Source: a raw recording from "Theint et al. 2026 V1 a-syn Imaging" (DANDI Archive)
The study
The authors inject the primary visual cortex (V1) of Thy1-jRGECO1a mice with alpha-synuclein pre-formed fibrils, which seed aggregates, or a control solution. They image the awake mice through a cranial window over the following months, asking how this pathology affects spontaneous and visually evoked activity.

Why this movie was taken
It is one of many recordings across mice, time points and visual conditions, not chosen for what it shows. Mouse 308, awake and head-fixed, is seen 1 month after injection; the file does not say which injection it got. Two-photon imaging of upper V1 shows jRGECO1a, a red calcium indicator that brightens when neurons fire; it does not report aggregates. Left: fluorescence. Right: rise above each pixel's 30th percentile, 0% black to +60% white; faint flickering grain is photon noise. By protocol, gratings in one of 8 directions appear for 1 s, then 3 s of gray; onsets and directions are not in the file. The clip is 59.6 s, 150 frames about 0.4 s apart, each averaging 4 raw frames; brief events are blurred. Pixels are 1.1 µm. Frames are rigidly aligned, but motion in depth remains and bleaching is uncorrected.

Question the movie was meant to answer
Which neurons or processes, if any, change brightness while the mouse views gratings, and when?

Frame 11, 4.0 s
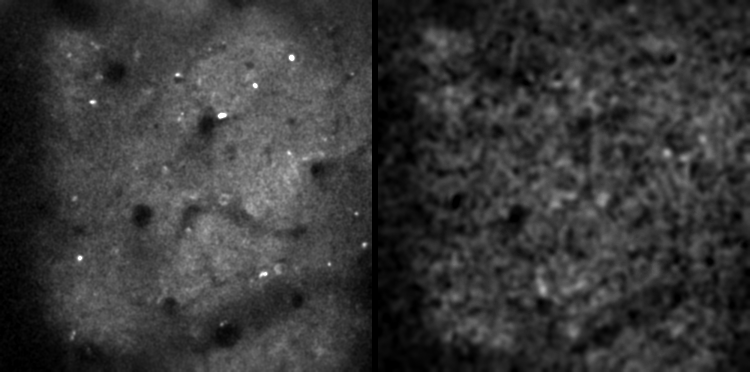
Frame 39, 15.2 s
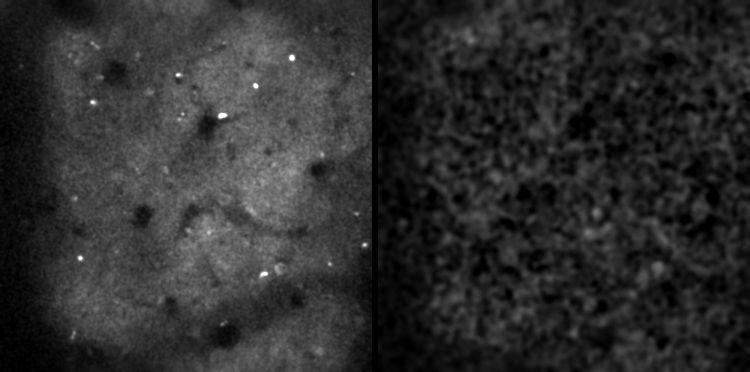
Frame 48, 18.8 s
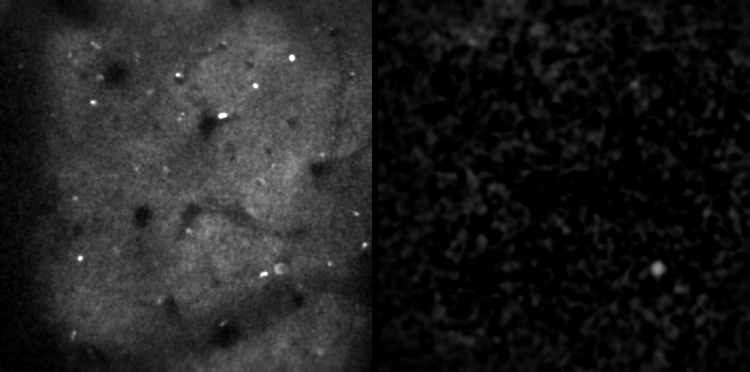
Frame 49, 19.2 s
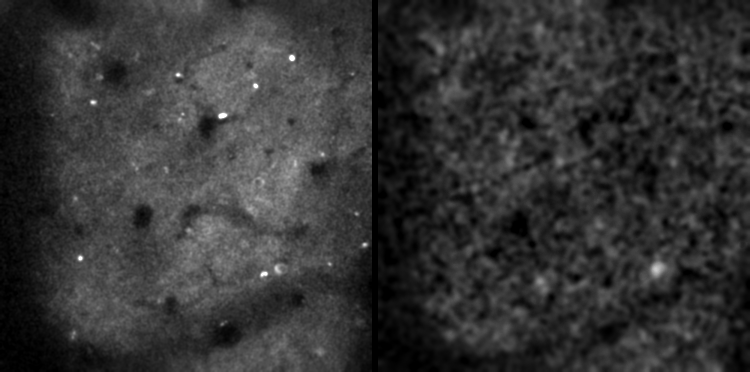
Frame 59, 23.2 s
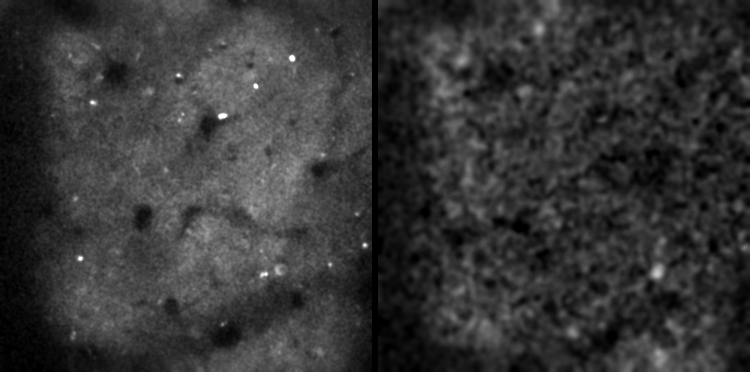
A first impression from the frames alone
Alternate surges look strong then weak, suggesting an 8 s pattern on top of the 4 s clock. The notes report weak surges near 31, 39 and 47 s and about 8% at 55.2 s against 13% at 51.2 s. The surges between them (27.2, 35.2, 43.2 and 51.2 s) look stronger. The sheets suggest the same earlier, with 3.2, 11.6 and 19.2 s fuller than 6.8 and 15.2 s, although 23.2 to 23.6 s is strong and prolonged. Bleaching would give a monotonic fall, not alternation. Four seconds is ten samples, so frame phase should not alternate either. Inference: if directions were shown in 45 degree order, cardinal and oblique gratings would alternate and could drive the population differently. Adaptation with slow recovery could also produce a two-cycle pattern, as could random order and chance.

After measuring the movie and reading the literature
Every-other-grating surges: weak pattern, possibly chance
In one minute from one mouse, the whole-field calcium surges to every other grating averaged about 4% of baseline larger than those between, but the difference could be chance and was not seen in three other mice; separately, the images suggest the gratings came in a fixed repeating order of eight.

The neuropil of this V1 field brightens every 4 s, with the grating protocol (0.25 Hz power 57 times the median). The surge scales with local fluorescence and has no additive offset, so screen light is not the source.

The claimed alternation is visible but weak. Surges at 3.2, 11.2, 19.2, 27.2, 35.2, 43.2 and 51.2 s are all at least 8.5% above pre-onset; 6 of the 7 between are at most 7.8%, and 23.2 s is the exception. The difference is 4.2% (p=0.008), holds in both halves and on leaving out any surge, and the cut-off 15th surge agrees. Yet corrected for choice of onset phase it is p=0.09, and asking whether any period stands out gives p=0.24. The zigzag count is unremarkable (p=0.15), 0.125 Hz power is not raised, and raw peaks lose significance after regressing out focus and motion (p=0.11). None of three other grating movies shows it.

The proposed cause has two parts. The first, an ordered stimulus, can be tested from the pictures. If directions recur in a fixed series of eight, response maps should repeat every eighth trial and, because opposite directions share an orientation, every fourth. They do in 2 of 4 grating movies: here (p=0.002 over all phases) and in mouse 342 (p<1/3000); lags 8 and 4 rank highest in both. Neither spontaneous movie passes (p=0.22, 0.64). Two grating movies do not pass either (p=0.24, 0.96), so the order is claimed for two recordings only. In 342 trials two apart are least alike, as orthogonal gratings would be; in the present movie that finer test fails (p=0.23), so the 45-degree step is inferred.

The second part, that cardinal and oblique gratings drive the field unequally, is untested. Directions are not logged, only four orientations exist, and a two-against-two split has a 1/3 chance of being the most extreme. Means for the four inferred orientations are 12.0, 7.6, 9.5 and 5.7, with wide spread in one.

Averaging and alignment cannot create alternation at ten samples per cycle, but a one-minute excerpt could by chance favour it. I give 45% to fixed order with unequal orientation responses and 42% to chance or arousal. Adaptation and an intrinsic two-cycle rhythm are unlikely.

The source paper could not be opened. The nearest opened work, PMC5519560, already shows orientation-informative, field-coherent neuropil responses in mouse V1. What remains is a weak alternation in one clip and a practical point: a fixed 32 s stimulus cycle seems recoverable from two recordings. Interest is low.

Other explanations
Chance or arousal over 14 surges, noticed by eye: about 42%. For: phase-corrected p=0.09, any-period p=0.24, 0 of 3 other grating movies. Against: leave-one-out, both halves, and the 15th surge agree. Chance in amplitude is compatible with the fixed order being real.
Adaptation with slow recovery: about 8%. For: lag-1 amplitude correlation -0.48. Against: absent in 3 other mice; would not make maps repeat at lags 4 and 8.
Motion in depth: about 3%. Evoked measures survive regression, raw peak does not. Sharpness is lowest at frames 62-74, so motion or arousal may explain the 23.2 s exception and the prolonged state (inference; no running data).
Processing: about 2%. Four-frame averaging cannot alternate, since 4 s is exactly ten averaged frames at the nominal 10 Hz; rigid alignment leaves small shifts; percentile baseline is constant in time. The excerpt could matter: with only 14 whole surges, the choice of minute may have favoured the pattern, and this cannot be excluded.

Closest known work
Nearest opened: PMC5519560 (passages). Same: mouse V1 neuropil responds to gratings reliably and coherently, and patches distinguish perpendicular gratings. Differs: pseudo-random order, OGB/GCaMP6s, no alternation found in the passages read. Left as new: only a possible alternation in one clip, and recovery of a likely fixed order from images, which is technical.
PMC9588922 (opened, passages): cites Roth 2012 and Kreile 2011 for over-representation of cardinal-tuned V1 neurons; own data behavioural.
PMC7092962 (opened, passages): orientation tuning by depth; no alternation in the passages read.
PMC9981605 (abstract only): random against predictably rotating gratings; different question.
PMC8643497 (opened): search words hit only references.

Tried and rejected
Light leak; depth and xy regressors; other onset phases (adjacent phases mirror the surge and its fall); amplitude repeat at lag 8 (r about 0.2-0.5 from 6 pairs, and lag 6 as high as 0.68 in one measure, so indecisive); 0.125 Hz power (negative); any-period test (negative). Maps without pre-onset subtraction do not show lag 8 clearly in the main movie (p=0.13 all pixels, 0.03 neuropil), probably because of slow drift. One spontaneous movie (mouse 308, 2 months) had an isolated lag-8 hit at one of ten phases and also ranks lags 8 and 4 highest, but corrected p=0.22.

